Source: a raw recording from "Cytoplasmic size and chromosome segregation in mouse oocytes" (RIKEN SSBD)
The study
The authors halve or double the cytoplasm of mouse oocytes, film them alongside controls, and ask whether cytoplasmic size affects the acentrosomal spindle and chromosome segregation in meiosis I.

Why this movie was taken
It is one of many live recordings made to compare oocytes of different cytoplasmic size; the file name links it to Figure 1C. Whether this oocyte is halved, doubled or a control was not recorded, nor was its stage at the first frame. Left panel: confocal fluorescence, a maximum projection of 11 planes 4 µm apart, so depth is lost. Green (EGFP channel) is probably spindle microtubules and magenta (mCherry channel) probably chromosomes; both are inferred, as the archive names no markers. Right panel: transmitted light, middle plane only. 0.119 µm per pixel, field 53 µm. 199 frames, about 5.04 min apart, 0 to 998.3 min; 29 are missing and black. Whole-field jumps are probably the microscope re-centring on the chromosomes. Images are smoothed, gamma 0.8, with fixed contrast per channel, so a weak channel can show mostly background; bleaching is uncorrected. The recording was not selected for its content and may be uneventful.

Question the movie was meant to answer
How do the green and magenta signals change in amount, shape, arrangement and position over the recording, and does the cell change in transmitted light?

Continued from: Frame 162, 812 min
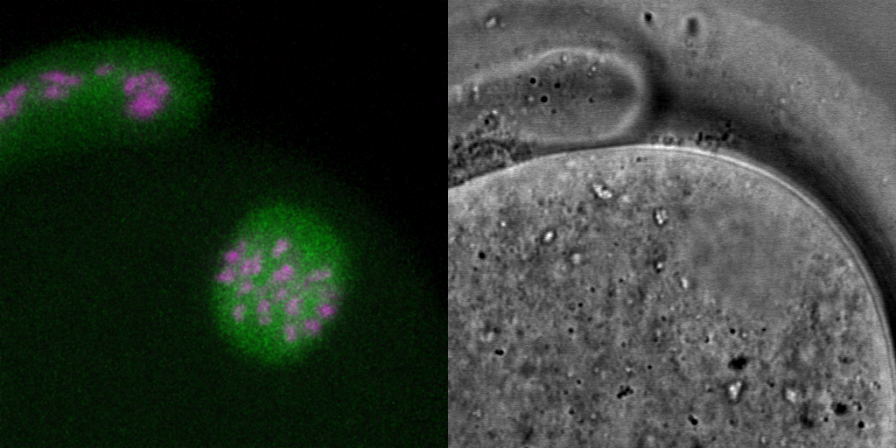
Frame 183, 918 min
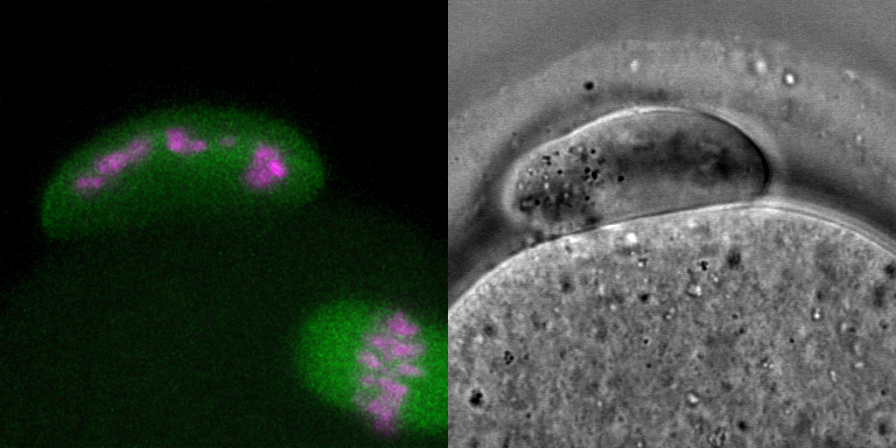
The oocyte is still holding in what is probably metaphase II, while its spindle keeps turning. Between 827 and 918 min the projected axis swings by about 70° relative to the polar body, from steeply angled to the nearest cortex to within about 30° of lying along it. The polar body hardly shifts, so the spindle turns within the oocyte rather than the whole oocyte rotating; uneven cortical pulling or cytoplasmic flow could drive this. In other metaphase II oocytes the spindle is actively held parallel to the cortex (PMC8448345).

The open oval of dyads closes toward an equatorial band while the spindle lengthens from about 19 by 16 µm to 22 by 14 µm. Both changes are expected if the axis also swings back toward the image plane, which supports tilting as the cause of the earlier rounding. The spindle is now slightly longer than when it formed, so some growth is also possible.

The band remains broad and ragged, with many dyads stretched along the axis, but no two groups move poleward. More than 100 further minutes without segregation strengthens the case for arrest. The spindle stays roughly 28 µm from the dense polar-body chromosome knot. Its granule-free zone fades while microtubules persist, probably because the transmitted-light plane now misses the spindle.

The polar body's edge is sharp again, supporting the earlier focal explanation. It keeps its chromosome clumps without an organised spindle.

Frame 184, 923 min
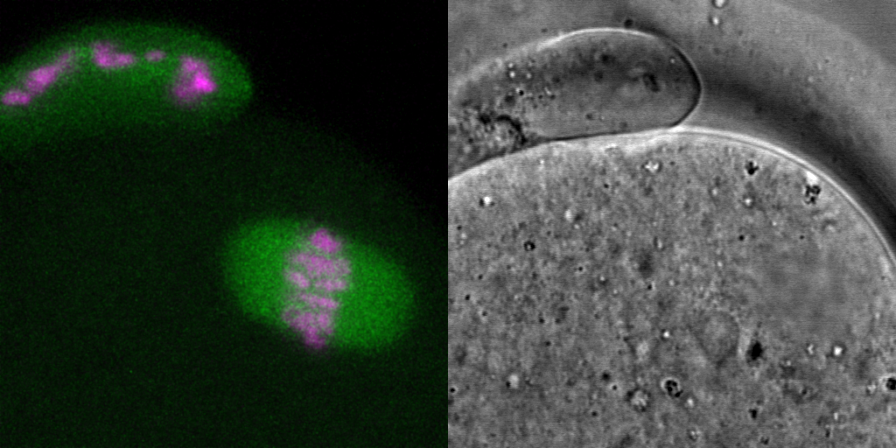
The oocyte is still holding in what is probably metaphase II; nothing has changed in its division state over these 5 min. The spindle, now seen whole, measures roughly 23 by 13 µm, close to its size at 897 min. Its dyads remain in a ragged equatorial band, with several stretched along the axis as expected for sister kinetochores under opposing pulls. The band looks slightly more compact, but that is within the range of earlier tilting, and no chromosomes move poleward.

The spindle stays about 28-29 µm from the polar body's chromosome knot, so it has not migrated; the apparent shift is re-centring. Its granule-free zone reappears in transmitted light, supporting the idea that the plane had missed a spindle that was still excluding organelles. The nearby cortex remains smooth, without a second polar-body bulge.

The polar-body chromosomes keep the same arrangement in diffuse microtubule marker, with no organised spindle.

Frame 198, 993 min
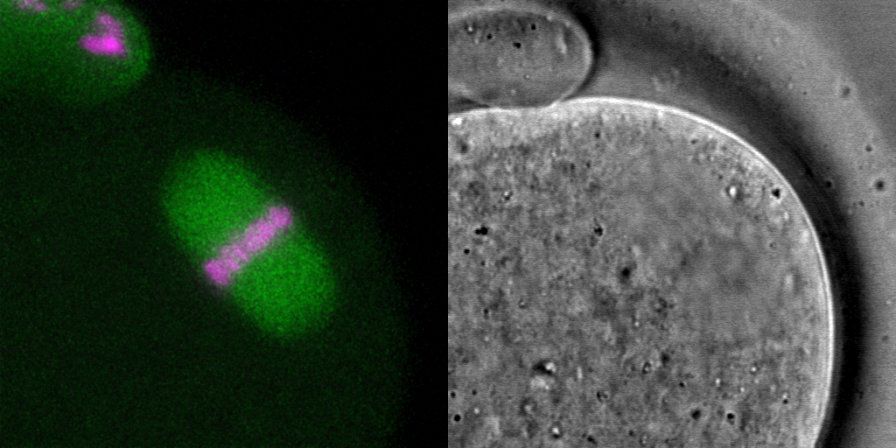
The oocyte now shows its clearest metaphase II plate: the dyads form a straight bar about 3 µm thick at half its brightness across the middle of the spindle. They lay in a ragged band about 5 µm thick by the same measure through 933 min, with a few bodies still toward either pole at 958 min, and the band narrowed from 968 to 993 min.

The spindle lengthens in projection from 22-23 to 24-25 µm while its axis swings roughly 30° relative to the polar body, coming to lie almost parallel to the nearest cortex. Tilt into the image plane could explain both changes, since a belt seen edge-on looks thin. But at 640-671 min the band was as deep as at 928-958 min on a spindle about 3 µm shorter, so real growth probably contributes, as may tightening by balanced sister-kinetochore pulling.

A single compact plate weighs against anaphase II, and the cortex has no second bulge, so probable arrest continues. The spindle has rotated in place, staying about 29-30 µm from the polar body's dense chromosome knot.

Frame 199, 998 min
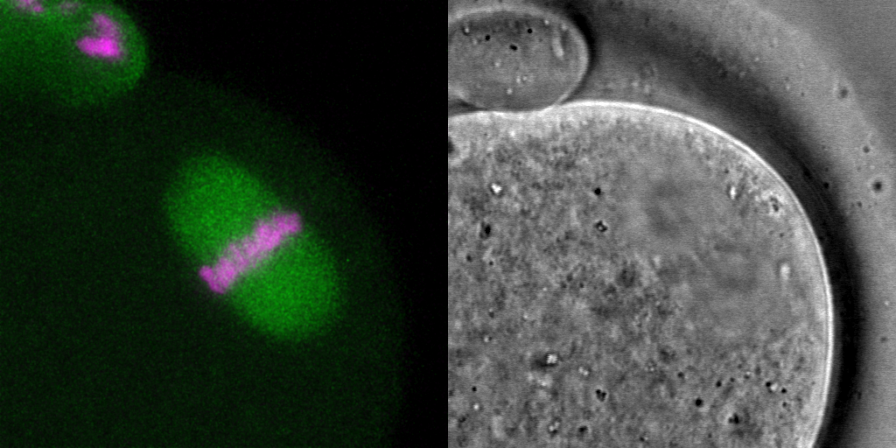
The oocyte ends the recording still in what is probably metaphase II arrest, with no visible change in division state over these 5 min. Its dyads stay in a single straight plate about 3 µm thick across a spindle still roughly 24-25 µm long. The plate looks knobblier and slightly longer, about 13 rather than 12 µm, with chromosomes reaching both spindle margins. A small turn of the spindle about its long axis or slight shifts of individual dyads could explain this, but nothing moves poleward.

The spindle stays about 30 µm from the polar body's chromosome knot, beneath a smooth cortex without a second bulge. Its granule-free zone is clearer, probably because the transmitted-light plane cuts it differently.

Nearly 400 min after alignment was first apparent at 605 min, sister chromatids have not separated. This fits Emi2 holding APC/C inactive until fertilization, although neither is visible. The polar body has built no organised spindle, and the oocyte's size class remains unknown.

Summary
Without centriolar centrosomes, this mouse oocyte assembled a microtubule spindle around its chromosomes and discarded half of them in a polar body. The germinal vesicle broke down between 5 and 10 min. A microtubule mass at 40 min stretched to about 32 µm by 81 min, spreading the bivalents along it. They gathered at the equator by 202-313 min as the spindle shortened to 24-25 µm, then repeatedly loosened and regrouped until 454 min, probably while the checkpoint restrained APC/C. The spindle appeared to edge toward the cortex, staying parallel to it.

Anaphase I probably began near 459 min; two sets lay 19-20 µm apart by 464 min and 28 µm by 474 min. The cortex had bulged over both sets by 464 min; the smaller bulge flattened by 484 min. The furrow pinched the midzone from 484 to 545 min, the spindle swung more upright, and the last thread was gone by 570 min.

Without re-forming a nucleus, the oocyte built a second spindle by 570 min; its last polar chromosome moved inward by 630 min. That spindle then turned by about half a circle in projection beneath the cortex. Its dyads stayed unseparated to 998 min, ending in a straight plate, which fits metaphase II arrest.

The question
The movie clearly answers how the signals changed in shape, arrangement and position. The microtubule marker goes from diffuse (0 min) to a barrel (55-454 min), an hourglass (494-514 min) and a second barrel (570-998 min). The chromosome marker goes from nuclear chromatin to an uneven band (393 min), two sets (464 min), and retained dyads beside scattered polar-body chromosomes (781 min). In transmitted light, the nucleus disappears, the spindle excludes granules and a polar body forms.

Changes in amount are only partly answered, because of bleaching, display contrast and clipping in the brightest frames. The summed bright microtubule signal changes little across anaphase, so its brightening there is mostly compaction. Segregation had no visible laggard at 464-474 min, but projection cannot establish correct chromosome number. The effect of cytoplasmic size is not answered: this is one oocyte of unknown class. Its cortical arc fits a circle roughly 68-70 µm across, against about 57 µm in three sister recordings, but one arc and their unknown classes do not settle it.

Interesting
1. The oocyte entered anaphase with its spindle parallel to the cortex, bulged over both chromosome sets within about 5 min, then kept only one bulge. The bulging is clear; competition between two Ran-GTP signals, as described for meiosis II (PMC8448345), is a guess. Test: image active Ran, myosin II and actin, and shift the spindle before anaphase.

2. The first spindle's band opened reversibly at 363 min and again at 439-444 min, only about 15-20 min before anaphase, and never looked as thin as the second plate at 993-998 min. Continued attachment correction is possible, but tilt and the larger size of bivalents contribute; confidence is moderate. Test: track kinetochores in 3D with a checkpoint reporter, comparing halved, control and doubled oocytes.

3. The second spindle's projected axis turned steadily by about 180° between roughly 640 and 998 min while the polar body shifted little, at times pointing steeply toward the cortex. The turn is clear; its cause is unknown, perhaps weak anchoring or cytoplasmic flow. Test: track both poles in 3D while imaging or inhibiting cortical actin and myosin.

4. Sister products of one division diverged: the oocyte built a spindle, while the polar body kept condensed chromosome clumps in diffuse microtubule marker. The difference is clear; the cause is unknown, perhaps too few MTOCs or assembly factors, or degeneration. Test: label MTOCs, measure Cdk1 activity and viability, and inject MTOC components or cytoplasm into the polar body.

